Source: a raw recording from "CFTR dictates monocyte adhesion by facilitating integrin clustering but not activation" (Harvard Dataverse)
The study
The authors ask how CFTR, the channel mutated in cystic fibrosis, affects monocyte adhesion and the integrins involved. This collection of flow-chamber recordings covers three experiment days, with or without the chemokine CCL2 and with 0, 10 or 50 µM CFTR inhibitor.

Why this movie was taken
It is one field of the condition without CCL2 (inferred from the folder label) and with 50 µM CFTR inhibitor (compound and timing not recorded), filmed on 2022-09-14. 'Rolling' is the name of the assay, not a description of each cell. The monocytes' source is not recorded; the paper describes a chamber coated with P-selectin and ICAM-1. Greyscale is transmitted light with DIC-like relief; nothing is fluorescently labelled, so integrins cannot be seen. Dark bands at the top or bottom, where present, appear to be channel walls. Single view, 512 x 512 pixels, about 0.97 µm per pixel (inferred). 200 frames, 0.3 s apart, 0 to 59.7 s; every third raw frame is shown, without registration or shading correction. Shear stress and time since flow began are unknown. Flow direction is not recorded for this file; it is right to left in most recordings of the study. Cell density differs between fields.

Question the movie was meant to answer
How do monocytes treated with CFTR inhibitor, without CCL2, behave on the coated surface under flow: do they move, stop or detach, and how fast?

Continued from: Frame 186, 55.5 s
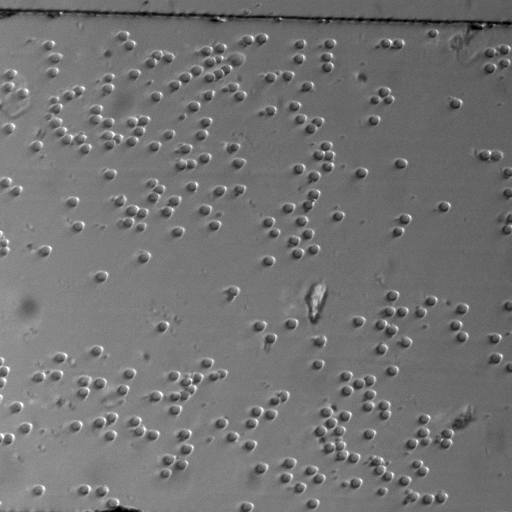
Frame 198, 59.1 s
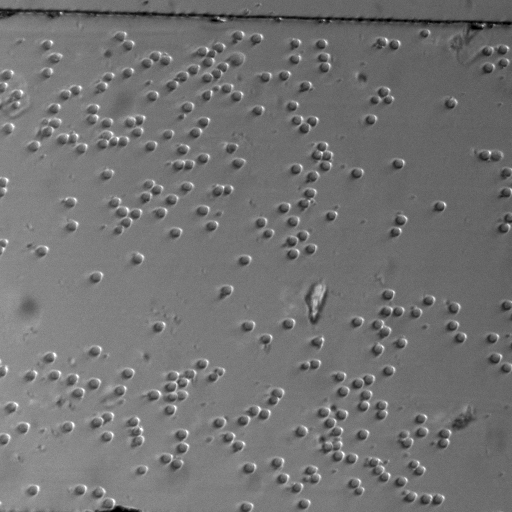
The monocytes are still rolling by slip and rebinding at the end, and capture continues. A small cell appears on the downstream side of a slow roller below the embedded debris at 57.6 s. It still touches the roller at 59.1 s, consistent with a fresh, neighbour-aided capture.

Release again takes two forms. The leading cell of a dense lower cluster creeps about 3 µm, jumps roughly 12 µm between 56.7 and 57.3 s, then slows to about 2 µm/s, as if new P-selectin bonds caught it in open space. The cell that left the string above the debris instead speeds up gradually, from about 4 to 8 µm/s, staying round, so it probably keeps rolling on fewer bonds.

The stationary pair has held for about 55 s; firm adhesion without CCL2 therefore looks possible but rare. No cell clearly spreads. Without untreated cells for comparison, this field cannot show whether CFTR inhibition causes the rolling.

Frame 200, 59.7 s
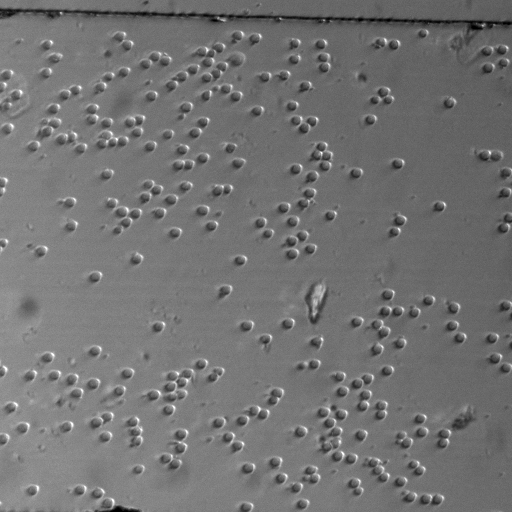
The monocytes end the recording still rolling at mixed speeds, and the latest neighbour-aided capture already looks insecure. The small cell below the embedded debris draws away from its slow helper, moving about 3 µm while the helper moves about 1 µm. By 59.7 s it has lost focus, so it may be lifting as its few P-selectin bonds fail. Whether it detached or was caught again falls outside the movie.

The cell above the debris keeps about 6 µm/s without blurring, consistent with rolling on few bonds. Near the downstream edge, a cell within the ring-shaped debris advances about 9 µm, a likely slip. Most others move no more than 1-2 µm.

The stationary pair has now held throughout. Across this minute, slow, unsteady rolling dominates, stable adhesion is rare, and no cell clearly spreads. That fits selectin-mediated rolling without strong integrin activation, but the missing chemokine alone could explain it; any effect of CFTR inhibition needs untreated fields.

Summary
Monocytes on a P-selectin/ICAM-1 coating are probably held by short-lived PSGL-1–P-selectin bonds that break at the rear and re-form in front. Here nearly all cells roll slowly in one direction (probably downstream, right to left) from 0 to 59.7 s. Cells followed for much of the minute have a median speed near 1.0 µm/s, most between about 0.7 and 1.5 µm/s, but many move in steps. Cells creep, jump 10-25 µm within about a second, then slow again (4.2-4.5, 45.0-45.6 and 56.7-57.3 s), as if bonds were lost and renewed.

Faster cells run into slower ones, so groups form and dissolve. Some cells seem to climb over neighbours and rebind ahead (15.0-15.6, 25.2-25.8 and 39.3-40.8 s); one drifts about 60 µm out of focus before recapture (18.3-19.2 s). Cells from the flow are captured, usually beside a roller, once in open space (46.2 s), where that cell then creeps at under 1 µm/s. A few cells never move. No cell clearly spreads, though one is drawn out behind the debris until about 24 s.

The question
The movie answers partly. It clearly shows that inhibitor-treated monocytes without CCL2 move by slow, unsteady rolling; comparing 0, 16.5, 30.6, 45.3 and 59.7 s shows this best. Bursts briefly exceed 10 µm/s, and released cells can cover 46 µm in 0.3 s (33.6-33.9 s). Pauses are common, but about five of some 225 cells move less than 4 µm in the minute. Detachment is less certain: one contact fails at 21.3-21.6 s and a cell smears away at 36.3 s, but fates are often lost. Other fields from that day help. Two untreated fields and one more 50 µM field all roll at about 2.1 µm/s with similarly rare stops, so this field's slowness is not shown to come from the inhibitor. In one field with CCL2 and the same dose, about a fifth of cells stay put, some looking flattened, so missing chemokine could explain the scarce arrest. Shear stress and integrin state remain unknown.

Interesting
1. A few cells stay nearly fixed while neighbours roll: the isolated pair, a lower-wall cell, and single cells in the upper and lower populations; one cell in an upper trio moves about 5 µm. This could mean pre-activated integrins, dense coating or, at the wall, weak flow. Neutrophils elsewhere can adhere firmly to P-selectin without chemokine (PMC5291781). The immobility is certain, the cause unknown. Blocking LFA-1 and Mac-1, or raising shear, would test it.

2. One touching pair in the lower upstream population appears to travel about 62 µm together (1 µm/s), its centres staying within about 11 µm. Several other close neighbours also stay together over 40-68 µm, although other pairs split. The cells may adhere to each other or simply match in speed. I am fairly sure of the pairing, unsure of adhesion. Labelling the cells, then blocking L-selectin or PSGL-1, would separate these.

3. New cells repeatedly appear against the downstream side of slow rollers (15.0, 23.4, 42.3 and 57.6 s). Leukocytes elsewhere tether through L-selectin and PSGL-1, so rollers may aid capture. The open-space capture shows they are not essential, though that cell may have struck a surface fleck. I am moderately sure of the pattern, but have not tested it against chance. Faster imaging with L-selectin blockade, at several cell densities, would help.

